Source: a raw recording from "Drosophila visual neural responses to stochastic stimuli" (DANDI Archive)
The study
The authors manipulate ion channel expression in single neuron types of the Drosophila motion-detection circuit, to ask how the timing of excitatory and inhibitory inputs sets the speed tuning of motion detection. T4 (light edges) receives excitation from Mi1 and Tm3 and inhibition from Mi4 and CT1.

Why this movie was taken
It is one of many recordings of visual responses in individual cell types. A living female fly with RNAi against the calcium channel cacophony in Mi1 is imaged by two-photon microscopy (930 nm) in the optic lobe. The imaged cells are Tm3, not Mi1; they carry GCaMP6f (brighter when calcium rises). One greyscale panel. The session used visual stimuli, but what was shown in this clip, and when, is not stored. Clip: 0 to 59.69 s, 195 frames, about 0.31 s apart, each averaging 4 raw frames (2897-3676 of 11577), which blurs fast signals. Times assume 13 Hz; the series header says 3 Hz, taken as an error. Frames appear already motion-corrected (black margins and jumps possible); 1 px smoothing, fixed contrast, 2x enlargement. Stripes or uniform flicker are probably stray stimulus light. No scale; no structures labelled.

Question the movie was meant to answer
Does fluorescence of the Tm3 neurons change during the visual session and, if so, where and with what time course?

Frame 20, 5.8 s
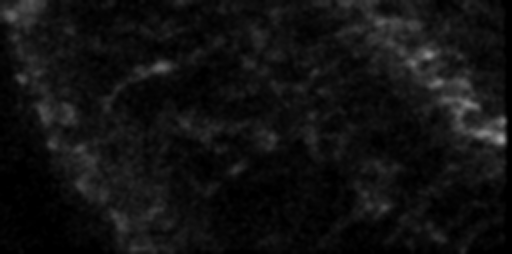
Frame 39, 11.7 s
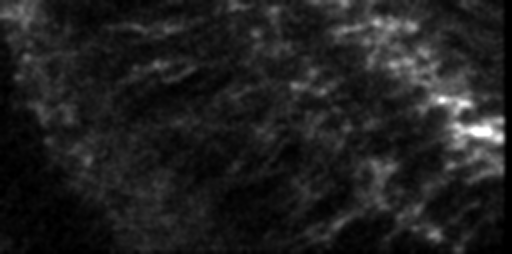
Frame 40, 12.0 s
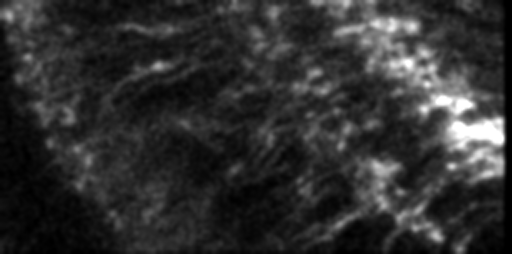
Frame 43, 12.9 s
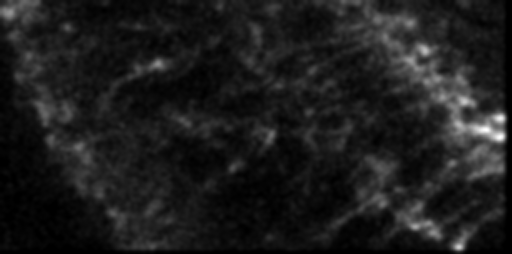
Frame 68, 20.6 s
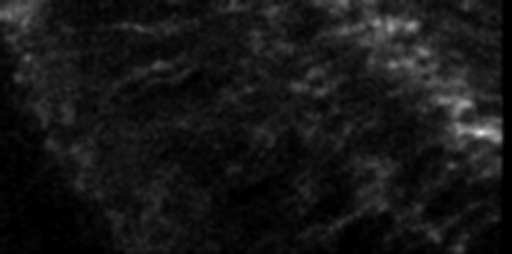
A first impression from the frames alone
A dip about 0.6 to 1.2 s before most main peaks, locked to the same phase. Folding the notes on the 33-frame cycle puts dips at 0.9, 11.1 and 31.4 s (frames 4, 37, 103), each three frames before a main peak. Dips at 41.8 s and at 51.4 and 52.0 s precede the next two peaks by two to four frames. The sheets show the last two clearly: the tissue is dim at 41.8 and 51.4 s, then the terminals saturate at 42.2 to 42.5 and 52.3 to 52.6 s. The notes judged several of these dips one by one as small movements, but recurrence at one phase asks for a common cause. A luminance decrement followed by an increment would fit Tm3's ON polarity, as would a stereotyped movement with the same trigger. No clear dip is recorded before 22.2 s, and the pattern was found after the fact.

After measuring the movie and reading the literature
Dips before peaks are real, not visibly phase-locked
In one fly's visual neurons, brief dimmings before the big calcium peaks are real, but over six 10-second cycles they fall at different moments, so there is no good evidence for a fixed event before each peak.

What could not be tested comes first. There is no stimulus log, no unaveraged or full-session data, and no direct measure of axial focus; the source paper was not readable. The cause of the dips is therefore inferred.

In this fly, Tm3 neurons alternate every 33 frames, about 10 s, between a quiet half and a fluctuating half with a large peak near its end. Four of the five flagged dips are clear; the fifth, frame 103, is a slight notch. In each clear dip, 99-100% of image blocks darken by a similar factor (0.56 to 0.75) and the pattern is kept (r 0.95-0.97). Sheets show the same arbors, dimmer.

The proposed phase lock is not supported. All six peaks have a local minimum two to four frames earlier, but shuffled cycles do so 67% of the time; only three of six have one at exactly -3, and chance gives that or more in 26%. Pre-peak waveforms do not repeat (r -0.14; p 0.84), nor does any of five regions show a trough at -3 beyond chance. The same test detects the peak and decay and a planted halving in 99-100% of runs, but a planted 30% dip in only 41-55%. So a strong fixed dip is contradicted and a weak one is open. No fixed-phase dip appears in 0 of 4 testable other flies, where the control was weak in one.

The likeliest source is Tm3 following a luminance noise sequence that changes each cycle. The dataset is titled for stochastic stimuli, deep dips number 9 in active against 1 in quiet frames, and dark regions flicker more in the active half in 5 of 5 periodic movies. Tm3's positive relation to luminance under noise is known. Against this, tissue fluctuation is barely or not raised in 2 of 4 other flies, and the dark corner here follows the tissue. Movement contributes something: shifts fit 27% of fast variance, and the brightness-corrected focus index is low at 8 of 9 active deep dips. Removing shifts leaves no repeat (p 0.93); axial movement is not excluded.

Processing matters. Averaging four raw frames sets the dip width and blurs timing to about 0.3 s; the excerpt leaves only six cycles, from which a chance alignment could be picked; motion correction does not explain the dimming (registration r 0.999), and fixed contrast does not vary between frames. The finding is best read as chance alignment of real fluctuations.

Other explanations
1) Fixed luminance decrement before a fixed increment: for, minima within -2 to -4 in 6 of 6 cycles and curvature 4 of 6; against, both expected by chance. About 6% at a weak level; a halving every cycle is contradicted (power 99-100%).
2) Movement or defocus: for, in the active half template correlation (rho 0.63), focus (-0.43), shift size (-0.34) and margin (0.38) covary with fast signal; shifts fit 27% of fast variance, 37% of total active variance; focus index folds non-randomly (p 0.01; p 0.10 after brightness correction); brightness-corrected focus index is negative at 8 of 9 active deep dips, mostly 0.3-2.0 SD. Against, image pattern r 0.95-0.97, uniform ratios, registration changes nothing (r 0.999), shifts and template correlation do not fold (p 0.66-0.88), and removing shifts leaves no repeat (p 0.93). Lateral shift as main cause is unlikely; pure axial movement is not excluded. About 10% as main cause.
3) Additive stray light: would change dim pixels more in proportion; ratios are flat. About 2%.
4) Laser or gain change: fits the uniform ratios, but 9 deep dips active vs 1 quiet. About 4%.

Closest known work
Nearest opened: PMC7069908 (passages), review: Tm3 is a band-pass T4 input; step responses reconstructed from white noise and calcium imaging. Same: Tm3, noise, calcium. Differs: averaged responses, no Mi1 cacophony knockdown, no pre-peak dip.
PMC8891015 (passages): Tm3 voltage positively correlated with luminance under 60 Hz binary white noise. Differs: voltage, spatiotemporal noise.
PMC13211874 (passages): Mi1, C2/C3, T4/T5 calcium to 5 s flashes and noise; other cells and manipulation.
PMC7655108 (passages): channel and T4-input context only.
PMC9474608 and PMC4243710: not available.
Left as new: nothing established.

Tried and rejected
First motion script failed on a library argument, rewritten. Shared noise sequence across movies: best lagged r 0.24-0.40 (dark) and 0.46-0.64 (tissue) at inconsistent lags, many with short overlap; not established. Row-stripe variance in the main dark corner gave no clean stimulus readout. Anchoring on periods 33.0, 33.1 and 33.2 gave no trough beyond 41-46. My first draft said dips were scattered in the active half in four other flies; that holds for two. Not runnable: folding raw frames over the whole session, alignment to the stimulus log, a direct axial-focus measure.

